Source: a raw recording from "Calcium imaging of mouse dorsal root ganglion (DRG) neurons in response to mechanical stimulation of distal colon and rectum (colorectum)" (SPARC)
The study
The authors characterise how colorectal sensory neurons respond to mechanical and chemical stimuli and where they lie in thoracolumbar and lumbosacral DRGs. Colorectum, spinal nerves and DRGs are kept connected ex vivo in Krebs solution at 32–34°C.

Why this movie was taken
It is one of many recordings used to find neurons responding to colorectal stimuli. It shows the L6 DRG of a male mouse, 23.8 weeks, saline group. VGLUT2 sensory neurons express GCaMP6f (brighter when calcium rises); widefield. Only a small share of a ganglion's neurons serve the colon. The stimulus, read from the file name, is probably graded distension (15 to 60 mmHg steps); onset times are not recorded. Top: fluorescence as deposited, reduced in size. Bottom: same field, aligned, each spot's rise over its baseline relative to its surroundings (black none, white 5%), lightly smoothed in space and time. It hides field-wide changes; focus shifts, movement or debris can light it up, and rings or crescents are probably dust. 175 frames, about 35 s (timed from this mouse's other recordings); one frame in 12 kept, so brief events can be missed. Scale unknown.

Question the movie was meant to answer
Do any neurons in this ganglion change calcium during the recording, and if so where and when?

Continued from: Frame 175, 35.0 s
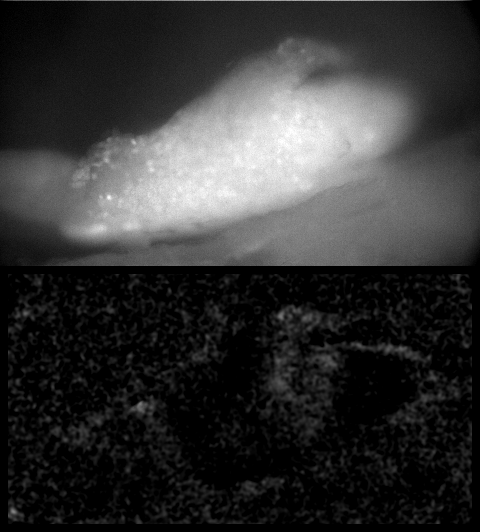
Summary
Sensory endings in the gut wall turn stretch into spikes. Spikes that invade the DRG soma open voltage-gated calcium channels; GCaMP6f reports the entry, and buffers and pumps then clear the calcium. In this L6 ganglion most somata stayed at baseline, and about ten changed. A lower-margin neuron was already loaded at 0 s, held until about 10 s and was near baseline by 15 s. Two different mid-ganglion neurons fired once each: one from 3.4 to about 7 s, the other from 10.3 s with a slow tail to about 18 s. An edge-side neuron fired briefly at 0.4 s and again from 19.7 to about 23 s. Five small neurons near the fold were active in four bouts, about 7.4–12.3, 14–19.5, 20.2–26 and 26.8–32 s, with changing membership, and one fired a last brief burst at 33 s. A soma on the lobe joined only in the fourth bout. Small shifts of the ganglion, at most about a tenth of a soma's width, accompanied the bouts and reversed near 12.1, 18.7, 25.1 and 31.6 s, as each ended. From about 32 s a broad haze, probably optical, grew as the fold cells fell quiet.

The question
Yes, a few neurons change calcium, and the movie shows where and when. The safest are the lower-margin neuron (lit at 0 s, near baseline by 15 s), the first mid-ganglion neuron (4.4 s), the second (11.7 s), the edge-side neuron (20.5 s) and the fold cells (18.3, 24.1 and 27.8 s); their somata rise 7–12% in the fluorescence itself, while the measured shifts could change them by less than about 0.5%. The lobe soma (29.0–30.2 s) is probable: larger shifts in the earlier bouts did not light it. The left-edge band, fold line, blurred patches and final haze are more likely movement or optics. Distension is the best explanation for the fold bouts, because their length and spacing suit the 5 s pressure steps this group has used (PMC6513768), but the stimulus times are missing, so this is inferred. The other cells' drive cannot be settled.

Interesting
1. Four bouts of about 5 s, 6–7 s apart, each with a tissue shift, look like four distension steps. Another distension recording from this ganglion also shows four such blocks, and two more show clear late blocks; two fluid-shear recordings do not. Gut contraction is less likely if the bath held nifedipine, as in earlier work (PMC6513768). Fairly confident of a shared mechanical drive, less of the pressures. Test: align raw traces with the valve log, and repeat with the steps reordered.

2. Membership changed between bouts: one fold neuron joined strongly only in the third, another and the lobe soma only in the fourth, while an early member nearly dropped out of the third. Rising pressure could recruit high-threshold afferents as others adapt, or independent bursts could overlap with the steps. Moderately sure of the identities, unsure of the classes. Test: repeated single steps at each pressure, scoring every cell.

3. Active somata sit side by side at the fold. High-threshold muscular afferents clustered caudally in L6 in earlier work (PMC6513768); coupling through satellite glia is another possibility, though it was reported to rise after colonic inflammation (PMC4602093) and this is a saline mouse. Good local focus could also exaggerate the cluster. Test: retrograde tracing from the colon, other focal planes, and gap-junction block.

4. The lower-margin and mid-ganglion cells ignored the bouts. In a shear recording with the same view, two other somata were loaded from the start, and the second mid-ganglion cell and two fold cells lit up too, so some firing is not specific to distension. These may be spontaneously active or serve another target. Test: recordings with no stimulus, and nerve block between gut and ganglion.

